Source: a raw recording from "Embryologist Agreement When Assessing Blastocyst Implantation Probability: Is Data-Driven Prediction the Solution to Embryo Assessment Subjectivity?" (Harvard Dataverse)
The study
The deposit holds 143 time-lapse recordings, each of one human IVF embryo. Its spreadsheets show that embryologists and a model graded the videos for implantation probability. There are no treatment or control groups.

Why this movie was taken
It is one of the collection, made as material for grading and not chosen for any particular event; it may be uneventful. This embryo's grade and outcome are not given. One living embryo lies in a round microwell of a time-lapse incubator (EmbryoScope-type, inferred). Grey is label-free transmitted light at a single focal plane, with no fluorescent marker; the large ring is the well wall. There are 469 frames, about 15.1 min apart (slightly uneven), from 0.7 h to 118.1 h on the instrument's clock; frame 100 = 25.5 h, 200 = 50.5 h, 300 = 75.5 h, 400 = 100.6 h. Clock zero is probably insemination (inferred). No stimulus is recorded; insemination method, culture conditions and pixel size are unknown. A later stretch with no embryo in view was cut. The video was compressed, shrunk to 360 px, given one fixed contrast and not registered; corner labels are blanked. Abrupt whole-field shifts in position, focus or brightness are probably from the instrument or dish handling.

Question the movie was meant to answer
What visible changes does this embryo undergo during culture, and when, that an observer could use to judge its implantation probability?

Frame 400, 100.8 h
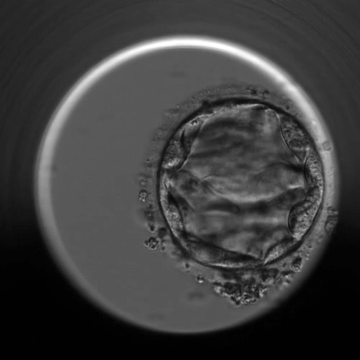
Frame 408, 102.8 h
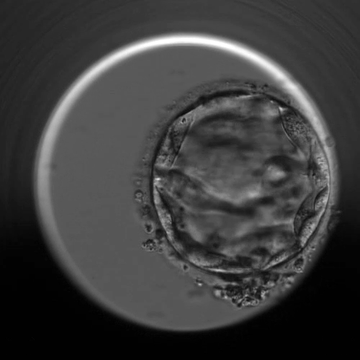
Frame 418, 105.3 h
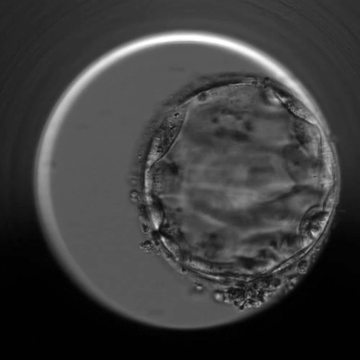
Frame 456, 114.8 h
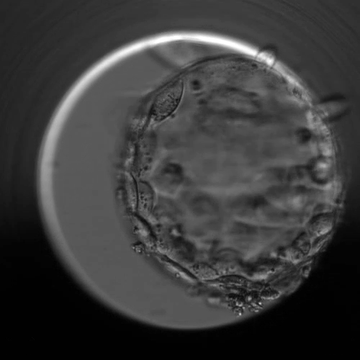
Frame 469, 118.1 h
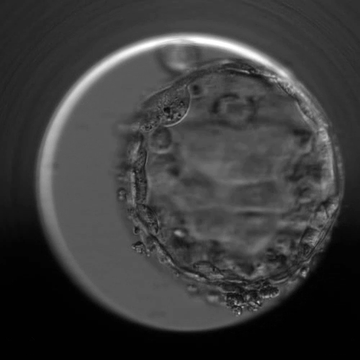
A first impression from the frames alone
Projections emerge, withdraw and return at the same zona site in step with blastocyst size. A smooth pale lobe stands outside the margin at 107.8 and 111.3 h. By the notes it is lost while the embryo dips in size, back at the same site at 114.4 h after refilling, and gone by 115.8 h as the embryo shrinks. A second lobe about 40 degrees further round is present at 114.6-114.8 h and vanishes with it. Recurrence at one spot suggests a fixed weak point or channel in the zona through which trophectoderm is pushed by pressure, rather than random blebbing. Reversible projection is distinct from committed hatching. A further guess: the sites lie roughly 50-90 degrees in projection from where the probable polar bodies first sat, so an ICSI puncture is one candidate weak point, though the insemination method is unknown.

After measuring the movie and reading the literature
Embryo pushes lobes through its shell, withdraws one
In one human embryo about to hatch, a small lobe appeared outside the shell, withdrew, returned at the same spot about three hours later and withdrew again, while a larger lobe elsewhere stayed out.

Three things limit this finding. Whether the lobes are trophectoderm passing through a hole cannot be tested without labels. The link to size rests on two events. Full withdrawal and return was seen in none of three other embryos.

By 105 h the embryo is a fully expanded blastocyst with a thin zona, against the well wall. Pale lobes then appear outside it at three places.

Lobe B, upper right, is the one first reported. After a faint bulge it is clear in frames 434-443, absent in 444-453, back in 454-459 and gone at 460. A local fine-structure measure follows this, apart from a raised late baseline where the embryo edge overlaps the ring. Against a debris bead on the zona, both clear appearances sit at about 208-209 degrees, though three early frames scatter by a few degrees. Lobe C, about 40 degrees away, appears at 455 and leaves with B. Lobe A, larger and not listed in the finding, appears at 429 and stays to the end.

B is lost in two of the three shrinkages that could test it, and C in the second. In the other, smaller dip (434-435) B strengthens, and A looks larger during the first. The dips are 2-3% of the radius, close to the fit error, though most tracked sectors move inward. B is out at 108 px yet in at 109 and at 113 px. Detrended correlations of 0.68 and 0.73 therefore show association over two cycles, not a pressure law.

Lobes occur in two of three other movies. In OYBM_756 one site is occupied from frame 419-420, changes constantly, and is not emptied by a clear collapse. In LPGR_486 a lobe appears in the last three frames. NSOY_802, less expanded, shows none.

The best account is reversible trophectoderm herniation through small openings or weak points in a thinned zona, with expansion permitting it and contraction or active movement withdrawing it; this is inference. Debris sharpness shows no step when B leaves, so whole-field focus is unlikely, but a single plane cannot exclude a lobe moving in depth. Debris is unlikely for B and C, less so for A. ICSI is likely from the denuded egg at 0.7 h, but one puncture cannot explain three sites.

Small trophectoderm projections through the zona are known in IVF and ICSI embryos (PMC7015891). What may be new is one lobe emptying and returning at its site while another stays out, in one embryo. The source paper and the 1996 original could not be read.

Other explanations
1) Active, actin-driven projections or blebs using the same openings: about 45% as a contributor. For: withdrawal in one frame, loose link to size, lobes changing between frames in OYBM. Against: B and C leave together with a contraction. Not separable without labels. 
2) Drifting debris: about 5% for B and C, about 20% for A. For: OYBM holds a free flake that flips between bar and rectangle, rather like A at 430-434. Against: no such flake in the main well in frames 380-428; A stays at the margin for 10 h; B recurs at one site. 
3) Focus or tilt moving a fixed lobe out of the single plane: about 10%. Test run: sharpness of zona debris, well ring and left trophectoderm shows no step at 443-444 or 459-460 (bead 11.75 to 11.26 and 10.65 to 11.60, within its usual scatter), and well position and brightness show none. Whole-field focus is therefore unlikely; a local tilt or a lobe moving in depth remains possible. 
4) Refraction of the ring by the approaching embryo: about 5% as the whole account; it explains the raised late B baseline, not C's outline beyond the ring. 
5) Committed hatching: not supported; no widening breach by frame 469.

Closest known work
Nearest opened: PMC7015891 (passages). Its introduction says IVF and ICSI embryos show two hatching patterns, including 'small trophectoderm projections penetrating the ZP'; its reference list includes Gonzales 1996 on trophectoderm projections in bovine, equine and human blastocysts (not opened). Same: the kind of structure. Left as new: one lobe seen to leave and return at one site while another stays out, in one embryo. 
PMC5383253 (opened, passages): mouse figure-of-eight hatching and small ICSI or assisted-hatching holes. Same: small openings; different: committed hatching. 
PMC3606362 (opened, passages): mouse zonae with 1-3 laser holes; more holes raise hatching and entrapment. Different: artificial holes. 
PMC6334947 (opened, passages): human thawed blastocysts, contraction in 22/28, hatching in 12/28. Same: contractions are ordinary; no lobes in the passages read. 
PMC12985992, PMC11595650 (not opened; abstracts only): zona thinning and expansion.

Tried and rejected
Plain difference from a reference ring was rejected as the lobe measure, as it rises smoothly with embryo overlap; a local fine-structure measure with a control sector replaced it. Lobe A's area is clipped by ring and embryo, so only its presence and share of the gap are used. Margin fits before about frame 418 have residuals over 3 px and are not relied on. The first statement that LPGR_486 had no lobe was wrong and is corrected. The polar-body angle was not measured: a projected angle cannot test a puncture site. Processing: the movie is one focal plane, so depth movement can mimic a change in lobe size; compression, resizing and fixed contrast apply to all frames and there is no averaging or registration in the source that could make a lobe appear, leave and return. My own registration used the left well wall; lobes are visible in unregistered frames too.

